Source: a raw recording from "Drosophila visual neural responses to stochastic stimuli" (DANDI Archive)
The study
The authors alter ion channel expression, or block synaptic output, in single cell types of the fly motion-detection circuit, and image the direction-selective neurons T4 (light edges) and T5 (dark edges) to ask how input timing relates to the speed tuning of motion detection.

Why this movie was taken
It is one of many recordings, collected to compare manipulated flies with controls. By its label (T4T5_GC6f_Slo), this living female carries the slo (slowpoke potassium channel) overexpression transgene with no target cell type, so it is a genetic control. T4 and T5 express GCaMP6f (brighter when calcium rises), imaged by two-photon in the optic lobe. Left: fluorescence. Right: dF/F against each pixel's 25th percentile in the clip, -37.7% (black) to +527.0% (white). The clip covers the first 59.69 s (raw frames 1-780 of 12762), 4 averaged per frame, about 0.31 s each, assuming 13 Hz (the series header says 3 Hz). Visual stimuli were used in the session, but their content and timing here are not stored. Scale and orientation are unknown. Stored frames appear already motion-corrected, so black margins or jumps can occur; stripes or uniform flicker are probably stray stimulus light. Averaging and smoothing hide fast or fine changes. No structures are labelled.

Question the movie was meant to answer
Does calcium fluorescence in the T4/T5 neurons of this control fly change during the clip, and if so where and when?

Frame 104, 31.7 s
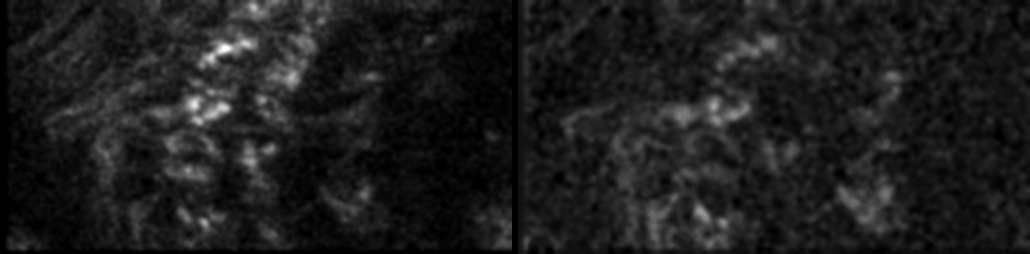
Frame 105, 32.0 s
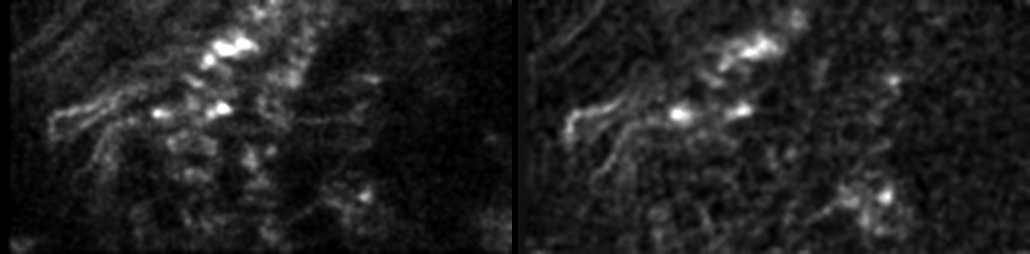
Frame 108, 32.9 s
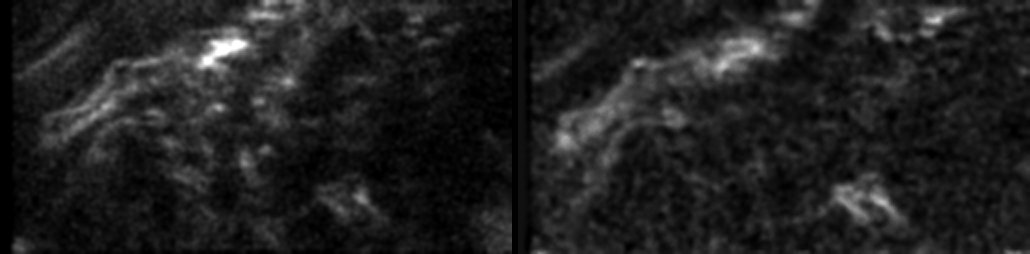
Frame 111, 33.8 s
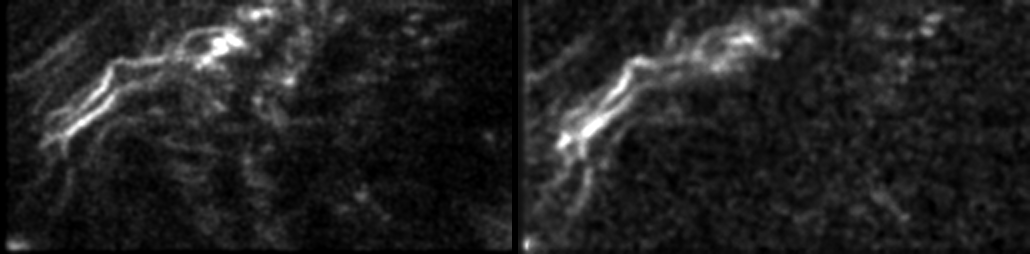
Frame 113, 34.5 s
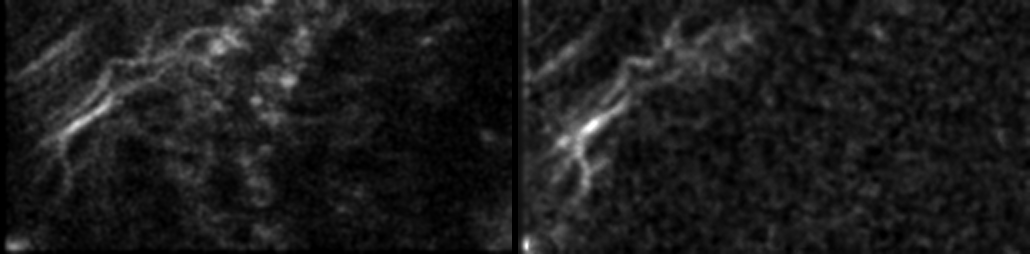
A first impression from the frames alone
The same microscopic activity sequence recurs after about 24.6 s. Seen: the two compact spots, strand, outer bend, long limb and inner neighbour light up in nearly the same order and with the same outlines at 31.7-35 s and 56.3-59.7 s. The notes give a mean map correlation of 0.78 at this delay. Inference: the same cells are driven again by a repeated input, so single-process reliability might be measurable. A stereotyped movement of the fly locked to the stimulus could also bring the same plane back, so repetition alone does not prove calcium entry.

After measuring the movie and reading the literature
Same fly motion neurons fire to repeated edge
In this one fly the same set of motion-sensing nerve branches lights up twice, in similar order and about 24.5 seconds apart, most likely because the screen brightened again in the same way, although a third brightening lit different branches.

The tests that matter most cannot be run here: the stimulus log and the rest of the 12,762 frames are not available, so the cause of the repeat is inferred.

T4 and T5 cells are the fly's first direction-selective neurons. In this control fly, one set of their processes is active twice in much the same way: 2 of 3 large events match. Two compact spots and a band strand brighten first, then a kinked neurite and its inner neighbour, at frames 104-115 and from 183. The maps correlate at 0.92, against at most 0.72 for any other separated pair, and still at 0.92 (raw change) with separate quiet baselines and no extra smoothing. The delay is 79.8 frames, about 24.4 s. The coarse order repeats: rho 0.86 over 33 peaks, many on shared neurites, and 0.78 over 9 better-separated peaks; with 4 peaks it is lost (0.40). Amplitudes vary between 0.66 and 2.28 fold.

Movement is an unlikely cause. Residual x-y shifts average at most 0.3 px and inactive tissue keeps its texture. That texture is rather similar between the two events (0.95), so a small common displacement remains possible. Averaging blurs order but cannot create the outlines, and the frames are not copies.

Timing points to the screen. All 3 large events begin as a faint, even background rises, and neither of 2 falls is followed by one. Activity follows the rate of rise of another fly's background better than in any of 186 time shifts (r 0.47), though three events are a small sample. In two other flies, waves cross the tissue both ways. I infer light edges alternating with dark ones, and mainly T4 cells; a full-field brightening is not excluded.

Several results go against a simple cycle. The first rise lit different processes in the same plane (r 0.02). Two flies repeat clearly, but at 156 frames, one weakly at 80, one is equivocal and one fails. Activity also occurs outside the rises, at frames 1-6 and 96-101. Edge order or direction probably differs between recordings, so a recurring map every 24.6 s should not be expected.

The source paper could not be opened. The nearest paper opened, PMC13211874, uses ON and OFF edges to select T4/T5 terminals; PMC10522332 sorts regions by edge response, and PMC8371135 scores repeatability. This is a real, ordinary repeat, with nothing new in principle.

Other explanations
1) Stimulus-locked movement (about 0.05). Against: mean residual shift at most 0.3 px (SD at most 0.73), near quiet frames; tissue away from activity keeps its texture, E2 vs quiet 0.88-0.94, quiet-quiet 0.86-0.96; raw rises of 4-8 fold. For: E2-E3 texture r is 0.95, near the top of that range, so a small common displacement or diffuse calcium is possible; depth position was not measured. 2) Stray light making the outlines (under 0.01): about 17 units, uniform, vs 770-1770 in neurites. 3) Chance spontaneous repeat (about 0.04): timing follows another fly's background, but only three events test this. 4) Spliced frames (under 0.01): a check. 5) Full-field brightening or flicker rather than edge motion (about 0.2, a variant within stimulus drive): the background rises over about 18 frames, and waves occur in 2 other flies, but main itself does not prove motion.

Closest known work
Nearest: PMC13211874 (passages opened): T4/T5 GCaMP6f recordings began with ON and OFF edges in four directions, used for automated selection of axon terminals; edges were repeated if the fly moved. Same: sensor, cells, edge-type protocol. Differs: other laboratory, not this fly, axon terminals rather than neurites. PMC10522332 (passages opened): similar imaging (6-13 Hz, 930 nm), ROIs assigned to T4 or T5 by light vs dark edges and averaged over trials. Differs: gratings as test stimuli. PMC8371135 (passages opened): response quality index across repetitions, the reliability measure suggested here; other cells. PMC5047565 (passages opened): direction-specific maps of T4/T5 terminals; gratings. PMC5582866 (abstract only): T4 ON, T5 OFF, four subtypes. Left as new: only this one recording's two repeats, no new principle.

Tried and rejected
My first draft counted 4 of 5 movies as repeating; a check narrowed this to 2 clear, 1 weak, 1 equivocal, 1 negative. It also said amplitude holds to 10-15%; the measured range is 0.66-2.28. Order among separated peaks weakens and is lost at 18 px spacing. Tested and rejected: plane shift in x-y, stray light, spliced frames, baseline and smoothing artefact. Frames 25-36 are not the same sequence. Ramp fits in main alone are poor (rises at 22 and 97), so another fly's background was used; in other2 and other5 its best lag against that fly is -6 and -7 frames (r 0.59, 0.44), so the clock is clean in few movies. Could not run: stimulus log, whole recording, depth estimate. Averaging and excerpting: 4-frame averaging (0.31 s) blurs order and could hide differences, and the 60 s excerpt gives only 2 repeats and cuts the second; neither could create matching outlines 80 frames apart. The 25th-percentile baseline is excluded as the cause.

